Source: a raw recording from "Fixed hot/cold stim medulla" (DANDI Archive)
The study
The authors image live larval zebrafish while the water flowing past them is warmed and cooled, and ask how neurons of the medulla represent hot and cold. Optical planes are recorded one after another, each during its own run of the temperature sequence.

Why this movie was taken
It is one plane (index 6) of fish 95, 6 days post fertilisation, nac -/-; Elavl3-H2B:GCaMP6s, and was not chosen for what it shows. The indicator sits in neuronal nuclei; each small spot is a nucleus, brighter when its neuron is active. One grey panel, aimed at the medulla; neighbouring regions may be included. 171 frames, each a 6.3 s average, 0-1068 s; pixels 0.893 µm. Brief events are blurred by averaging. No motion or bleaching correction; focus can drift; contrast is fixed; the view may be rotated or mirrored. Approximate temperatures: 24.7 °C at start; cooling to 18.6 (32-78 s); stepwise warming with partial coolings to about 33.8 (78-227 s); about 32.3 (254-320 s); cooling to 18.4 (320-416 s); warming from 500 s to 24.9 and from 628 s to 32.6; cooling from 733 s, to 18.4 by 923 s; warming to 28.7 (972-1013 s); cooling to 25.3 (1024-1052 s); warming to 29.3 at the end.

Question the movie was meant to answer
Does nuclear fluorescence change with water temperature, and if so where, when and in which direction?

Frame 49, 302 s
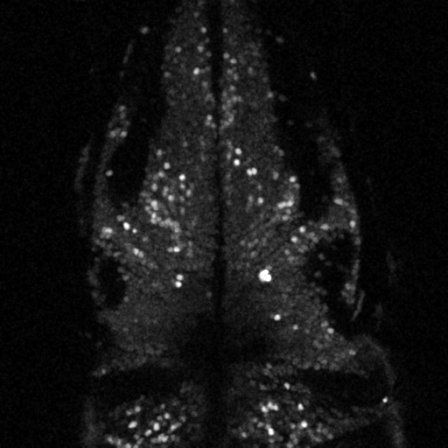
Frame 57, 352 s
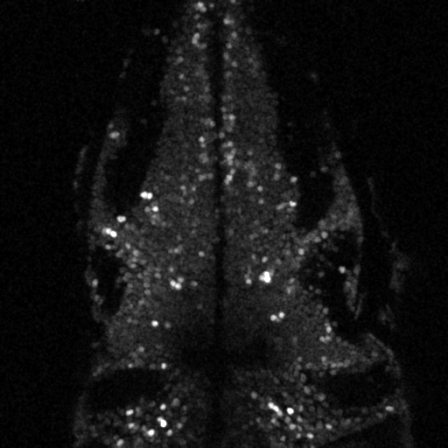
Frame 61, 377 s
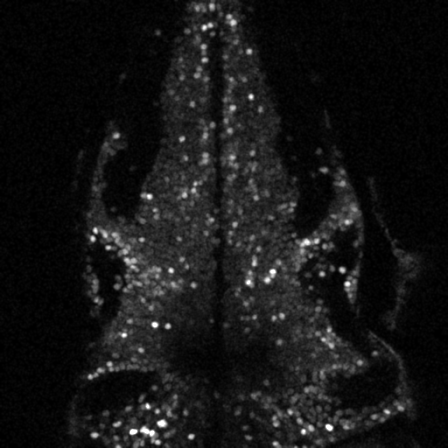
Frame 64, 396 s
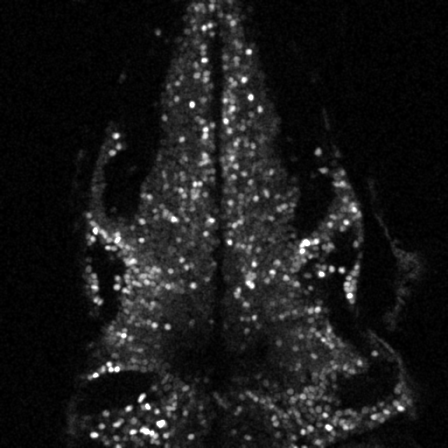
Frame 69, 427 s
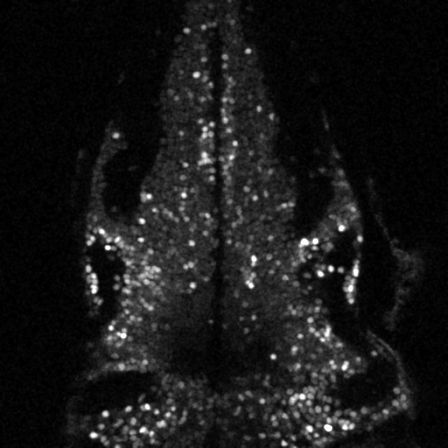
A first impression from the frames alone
A few tightly packed neurons build up slowly in heat and outlast it. The group is clear by 201 s and very bright through 333 s. It reappears at 691-697 s, about 30 s after the heat plateau began, and persists through 785-792 s as the water cools to about 25-27 °C. The surrounding lateral hot groups peak and decline earlier. It is absent at 546 and 584 s in nearly the same plane near 25 °C. The delay and slow loss look longer than nuclear GCaMP6s kinetics alone would give. Inference: these cells may integrate heat or hold a heat-related state. The one-sided strength could be real or could come from a tilted plane.

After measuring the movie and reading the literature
Three touching hindbrain neurons respond late to heat
In one young zebrafish, three touching hindbrain neurons lit up about half a minute later than most nearby heat-responsive neurons in both long warmings, and two of the three still glowed faintly about a minute after the water had cooled to 25 °C; the large focus drift does not explain the late start.

The tests that would settle the cause are missing: graded heat pulses, registered volumes, a cytosolic indicator, behaviour, and the same plane in a second fish. What follows is one fish, one plane, three nuclei and two long warmings.

Three touching hindbrain nuclei begin to glow late in heat. The first worry is focus, which drifts strongly with temperature and changes which nuclei are seen. I compared frames by the texture of dim surrounding nuclei, with the cluster masked. For 25 of 25 sampled frames with the cluster lit, a similar frame exists with it dark, some of them already at 27-31 °C early in a warming. Drift does not create the response.

In the second warming, from 666 to 691 s, water was steady at 32.5 °C and the plane nearly fixed, yet the signal rose from 0.33 to 0.84 of full display. All three nuclei were at 17-33% of their later level when 38 other heat nuclei had reached a median of 72%. Seven of the 38 were just as slow, so the cluster is not unique. In the first warming it rose while the water briefly cooled, though focus moved too.

The slow loss is weaker. Near 24 °C two of three nuclei were about twice as bright as in matched frames before heat, in the one cooling that allows the test. That glow was nearly level for 25 s, then fell quickly as the water cooled again, so part of it may be ordinary temperature tuning. Whether lateral groups decline earlier cannot be said, because they leave focus.

Temperature averaged over roughly 20-60 s, then thresholded, predicts the unseen half better than present temperature in both directions (0.925 against 0.45; 0.94-0.97 against 0.79). With a focus term, a 10 s filter does as well in one direction but not the other. The silence in a last brief warming fits, but a simple threshold would also give it.

Averaging over 6.3 s cannot make a 25-30 s delay. Fixed contrast clips the peaks, so plateau shape and the true start of decline are hidden; a single optical section cannot tell tilt from asymmetry. Slow calcium clearance could lengthen the loss but not delay the start. Integration, hysteresis and a slow arousal state remain open.

None of five other movies holds this plane, and fish 72's pair follows focus. The record reports no results. PMC10310322 cites heat-integrating neurons and used a 10 s window. What is left as new is one slow, compact example.

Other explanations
1) Axial drift alone, about 7%. For: large focus movement coupled to temperature; the set of visible nuclei changes. Against: 25 of 25 matched off frames, rise within frames of C 0.85-1.00, filter still helps with a focus term. Drift does shape the group and much of the apparent lateral decline.

2) Slow nuclear GCaMP or slow calcium clearance in very active cells, about 15%. For: PMC10310322 calls this indicator slow. Against: 20 of 26 other well-fitted heat nuclei have best tau 0-20 s, and clearance would not delay the start. It could account for the slow loss.

3) High threshold with hysteresis, or a slow heat-evoked arousal or effort state, about 30%, overlapping the best reading. Two long pulses without behaviour cannot separate this from integration.

4) Water or fish warming later than recorded, about 2%: lateral cells in the same frames fit best at tau 0.

5) Residual glow is ordinary tuning to about 24 °C rather than after-heat memory: about 30% for that part. For: level from 848 to 873 s, then quick fall with cooling. Against: about twice the pre-heat level at 24.7 °C in matched planes.

6) One-sidedness: tilt or true asymmetry, cannot tell; the mirror pair peaks at a different focus level.

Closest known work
PMC10310322 (eLife 2023, MINE; opened, passages read). Same: larval zebrafish, H2B:GCaMP6s, heat stimuli, heat cells working over slow timescales; it cites earlier neurons 'consistent with integration of temperature fluctuations' (Haesemeyer 2019, not opened). Differs: its history window was 10 s, which it says may be too short. What is left as new: one compact cluster with a lag of roughly 20-60 s, in one fish. PMC6936144 and PMC10166860 (persistent hindbrain activity for eye position and heading): abstracts only, not thermal.

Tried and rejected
Temperature correlation alone (confounded by focus). Skin and cavity size as focus measures. Fish 72's pair as a homologue. Uniqueness of the late start (7 of 38 others as late). An exact tau (halves prefer 20 and 50 s). Peak shape (saturated). Persistence as a firm claim (2 of 3 nuclei, one episode, ends with renewed cooling).

